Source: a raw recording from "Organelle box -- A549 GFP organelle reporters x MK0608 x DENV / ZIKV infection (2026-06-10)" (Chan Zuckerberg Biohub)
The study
Live A549 human lung adenocarcinoma cells carrying one GFP organelle marker and one mCherry virus reporter are imaged with dengue virus, Zika virus or no infection, and with the replication inhibitor MK-0608 or its solvent DMSO. The collection lets organelles and reporter be compared across these arms.

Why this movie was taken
It is one of nine fields of the uninfected, DMSO (vehicle) control; fields of one well may overlap. Top left: GFP-G3BP1, a stress-granule marker (maximum projection, perhaps not the cells' whole depth). Top right: label-free phase, one plane. Bottom left: mCherry pAL40, a dengue infection sensor; from general knowledge, such sensors are anchored in the endoplasmic reticulum and move into the nucleus when the viral protease cuts them. Bottom right: merge, GFP green, mCherry magenta. Spinning-disk confocal, 0.352 µm per pixel. Only 4 frames, at 0, 6, 12 and 18 h after the first, so cells can move, divide or detach unseen. Contrast is fixed, gamma 0.7; the brightest parts can saturate. Bleaching, drift and focus are uncorrected. Nobody chose it for what it shows; it may be uneventful.

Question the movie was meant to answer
Without virus or drug, how are G3BP1 and the sensor distributed, and do they or the cells change over 18 h?

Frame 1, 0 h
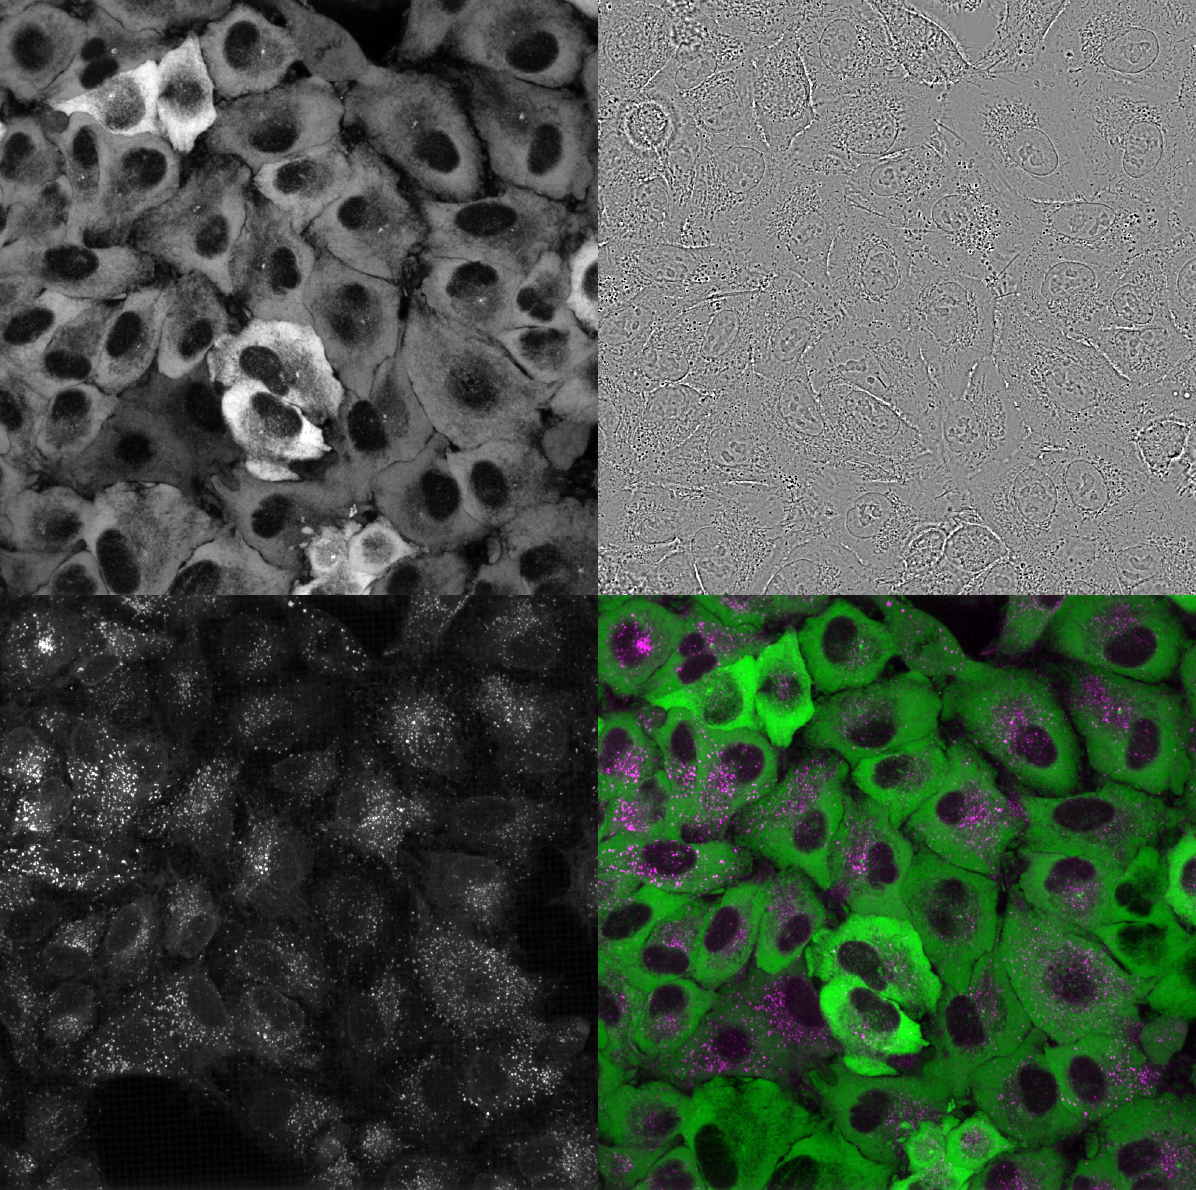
These A549 cells form a nearly confluent epithelial sheet, and their G3BP1 is in its resting, dispersed state. G3BP1 is an RNA-binding protein. In other work, when stress stalls translation and releases mRNA from ribosomes, it binds that RNA and condenses into stress granules, and flaviviruses such as dengue can interfere with this. Here GFP-G3BP1 fills the cytoplasm smoothly and is kept out of the nuclei. The few tiny bright specks in some cells are too sparse to suggest a stress response. A few cells, including an adjoining pair mid-field, carry far more G3BP1 without obvious granules, so high expression alone has not triggered condensation.

The sensor should stay tethered to the ER until viral protease cuts it, and nuclei are indeed largely free of it, as expected without infection. Its faint cytoplasmic haze and nuclear rims fit ER, but the strongest signal is in puncta, often clustered beside the nucleus. These are probably lysosomes or aggregates, since mCherry survives lysosomal acid; no marker tests this. Some G3BP1-positive cells almost lack sensor, so expression is mosaic.

Most cells are spread, with intact nuclei and nucleoli in phase; a few are rounded, one group with fragments beside it, perhaps dying. The next 18 h test whether this baseline holds.

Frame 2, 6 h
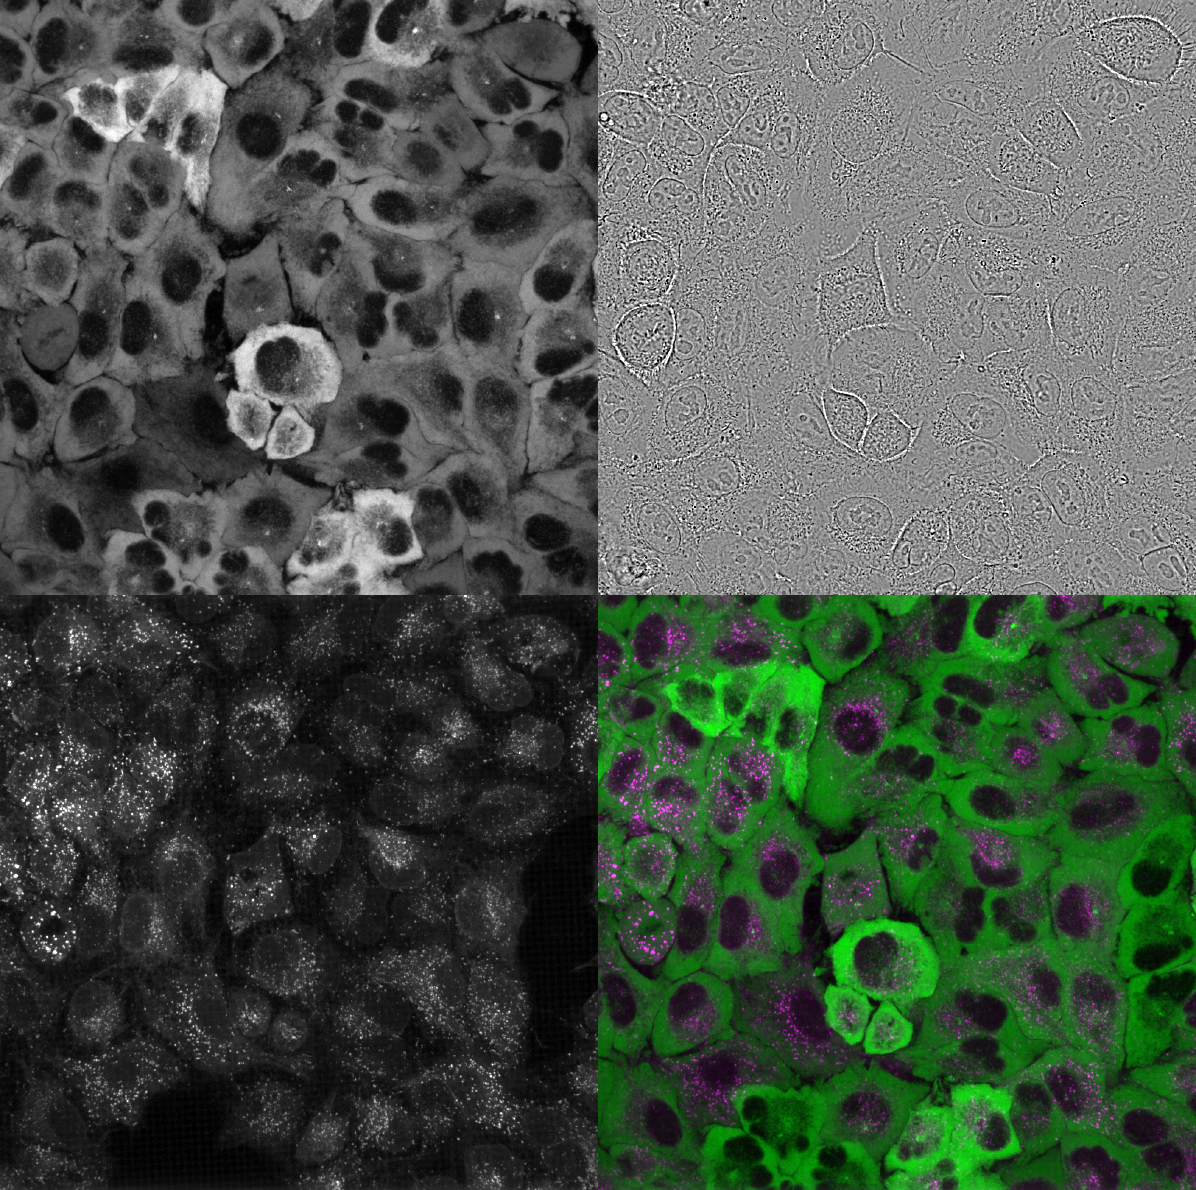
Over these six hours the sheet kept growing: cells are more numerous and many are smaller, as expected for unstressed A549 cells. Of the bright mid-field pair, one cell remains large, while beside it sit two small, rounded, equally bright cells, probably daughters of the other. The bright upper-left group has also gained cells, so high G3BP1 expression seems to pass to progeny. A few cells, including one just above that trio, have refractile edges and G3BP1 throughout with only a faint dark streak, suggesting mitosis: once the nuclear envelope breaks down, G3BP1 can enter all but the chromatin.

Lobed or multipart nuclei are now commoner; they may be recently re-formed after division or reflect faulty segregation.

The earlier suggestion that the rounded lower group was dying now looks doubtful: spread, bright cells with nuclei occupy that site, possibly daughters that re-flattened.

G3BP1 otherwise stays diffuse with sparse specks, and the sensor stays punctate and largely excluded from nuclei, so division brought neither stress granules nor obvious false sensor activation.

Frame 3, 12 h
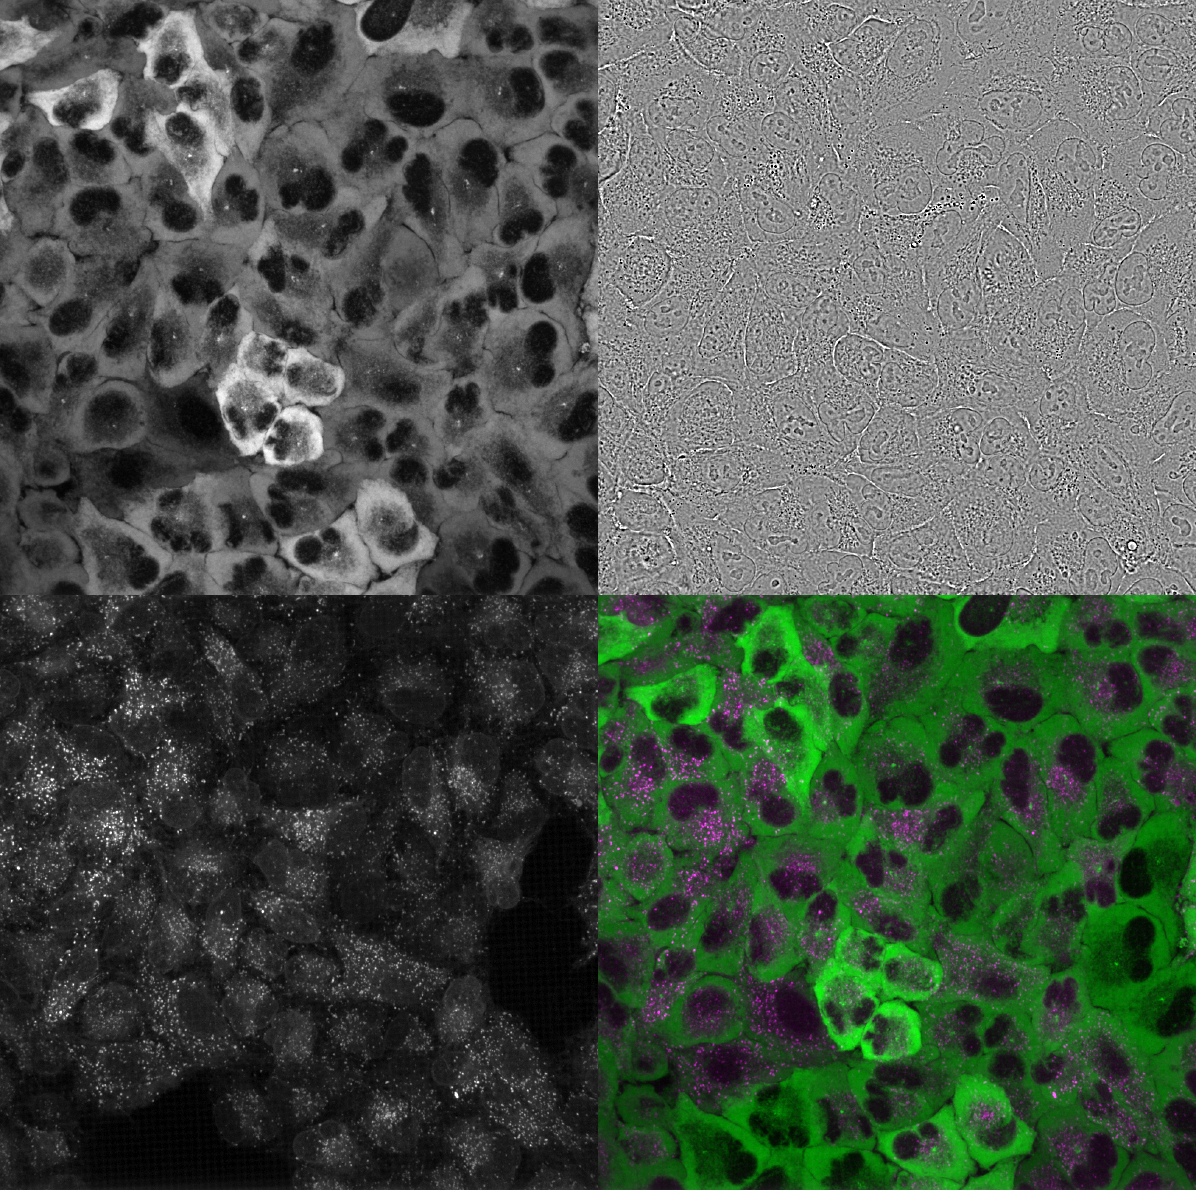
The sheet is still proliferating and packing tighter. The bright mid-field trio is now four similar-sized bright cells: the two small ones have probably grown and spread, while two new cells occupy the large cell's place, as if it too divided. The original pair thus probably gave rise to four cells in 12 h, supporting inherited high G3BP1. The gaps above them have closed, and the suspected mitotic cell there has been replaced by cells with clear nuclei, consistent with completed division. Farther up and to the right, a rounded, refractile cell with G3BP1 throughout may now be in mitosis.

Lobed nuclei have become more widespread and persist in the probable older daughters, weakening the idea that they are only a brief post-mitotic stage. Faulty segregation or nuclear deformation is possible; without a chromatin marker, neither can be distinguished.

G3BP1 remains diffuse; many cells have just one or two juxtanuclear specks, unlike a scattered stress-granule response. Sensor puncta are weaker in parts of the sheet, perhaps through dilution, bleaching or focus, but nuclei show no clear gain. Sensor-poor patches persist.

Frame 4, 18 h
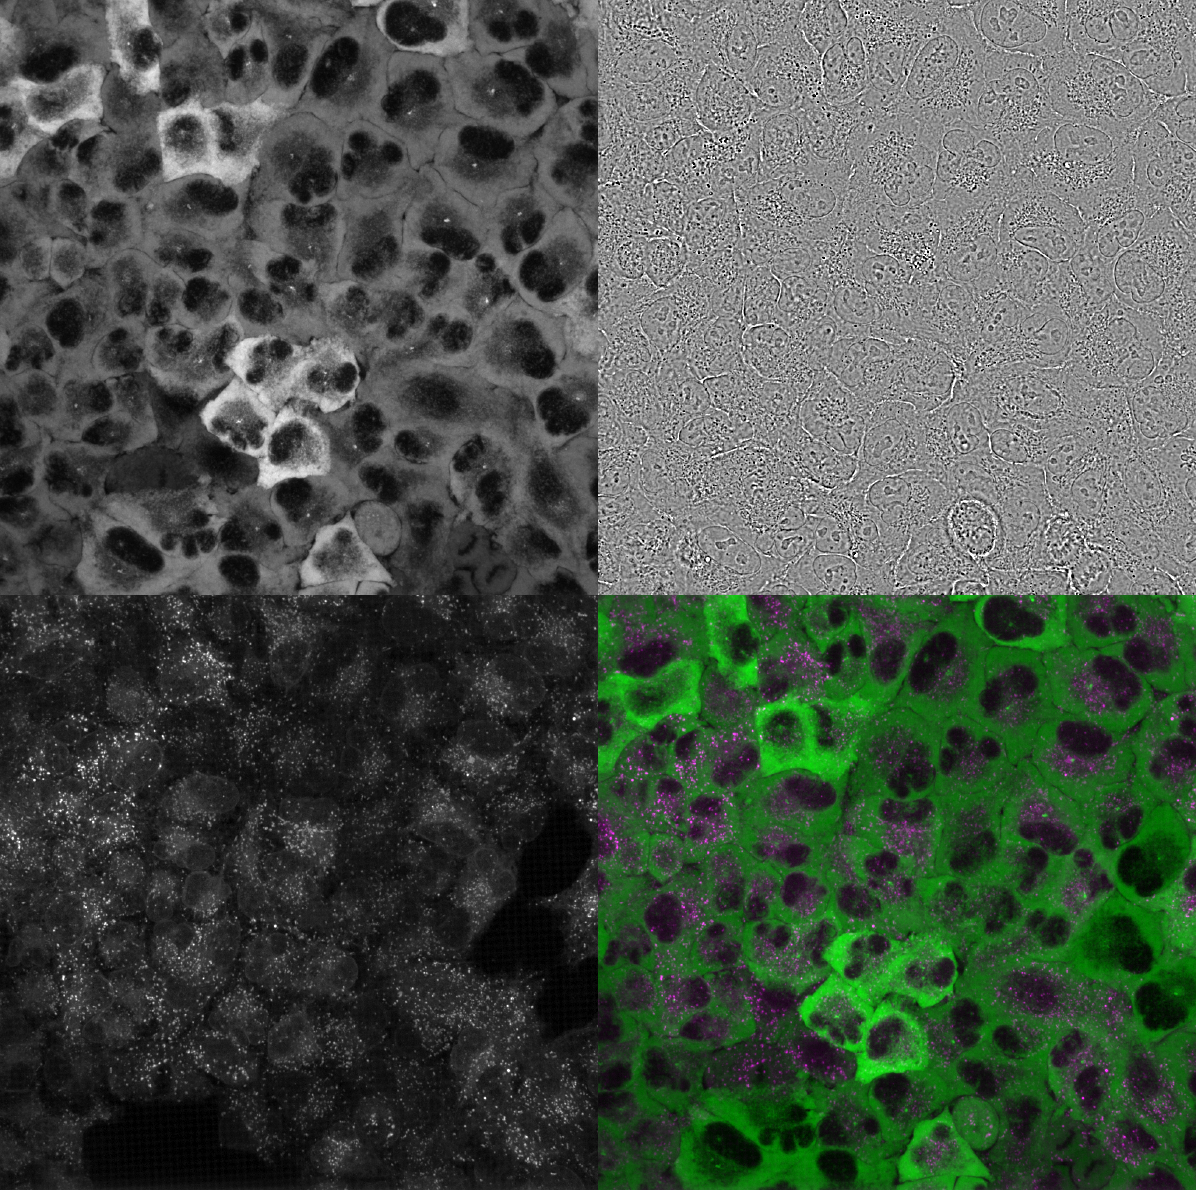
The sheet is still turning over and rearranging, but G3BP1 and the sensor have not switched state. Near the left edge, one rounded cell with G3BP1 throughout has been replaced by two small, touching round cells, most likely fresh daughters. The four bright mid-field cells have not divided again; they have spread into angular, tightly fitted shapes, as expected of interphase cells re-adhering. Their nuclei remain lobed, so this shape is not just a brief post-mitotic stage.

Low in the field, a rounded, refractile cell with diffuse G3BP1 could be mitotic or dying. Granular neighbours with distorted outlines make local death possible, but one frame cannot decide.

G3BP1 still forms only sparse specks, so crowding has not provoked an obvious stress-granule response. Sensor puncta look finer and more dispersed in places, with no convincing nuclear accumulation. Sensor-poor patches keep their places, though sensor-positive cells now press into the right-hand one, fitting stable mosaic expression in a moving sheet. The uninfected baseline holds across 18 h.

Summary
A549 cells keep dividing and refitting themselves into an epithelial sheet while both reporters stay at rest. With no obvious stress, G3BP1 stays dispersed in the cytoplasm; with no viral protease, the sensor should remain ER-tethered and outside nuclei. At 0 h the nearly confluent cells mostly had smooth oval nuclei, diffuse G3BP1 and punctate sensor, and one cell was probably in metaphase. By 6 h cells were more numerous and often smaller, another cell was in metaphase, and one of two neighbouring high-G3BP1 cells had probably divided into two small, round cells. By 12 h four bright cells stood there, as if the second had divided too, and remaining gaps had largely closed. By 18 h those four had spread into angular shapes, a likely daughter pair lay near the left edge, and a cell low in the field was caught in late anaphase or telophase. By rough count the field went from about 50 to nearly 90 cells. Lobed or multipart nuclei became common from 6 h onward. A rounded cell low in the field at 18 h could be mitotic or dying.

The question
Largely answered. All four frames show G3BP1 diffuse in the cytoplasm and largely excluded from interphase nuclei, with no increase in its sparse specks and no widespread stress-granule response. The sensor is mainly in cytoplasmic puncta, with faint haze and rims; its nuclear level stays about nine-tenths of that just outside, with no typical rise. The brightest puncta dim by about a quarter over 18 h while haze does not fall, possibly through dilution or focus. Both reporters can respond: in a dengue-infected field of the same collection, most nuclei fill with sensor and G3BP1 granules appear in many cells. The cells here change more than the reporters: they multiply and crowd, and their nuclei become more lobed (compare 0 with 18 h). Six-hour gaps could hide transient granules, and without a solvent-free arm DMSO's effect cannot be judged.

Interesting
First, lobed nuclei spread through the sheet and persist in the probable daughters from 6 to 18 h. They also occur in other fields of this well, some already at 0 h, and in the infected field, so neither infection nor the filming here is needed to produce them. Segregation errors, crowding or light damage could cause this; the one late division caught shows no lagging chromatin, too little to decide. I am confident of the increase by eye, not the cause. A chromatin label imaged every few minutes, at different densities and light doses, would separate these.

Second, high G3BP1 appears heritable: the bright pair probably became four bright cells by 12 h, and their G3BP1 stayed diffuse. Stable differences in transgene expression could explain this; confidence is moderate because these divisions were unseen. Lineage tracking and arsenite, which induces stress granules, would test inheritance and whether these cells condense G3BP1 more readily.

Third, most sensor signal is punctate, although an intact ER-anchored protein should look reticular. Puncta also occur with MK-0608 and persist in infected cells whose nuclei have filled with sensor, as if this pool is not available for cleavage. Lysosomal turnover could leave acid-resistant mCherry [PMC3931630]; aggregation is an alternative. The pattern is clear, its identity a guess. LAMP1 co-labelling, lysosomal inhibition and blots for mCherry fragments would test it.

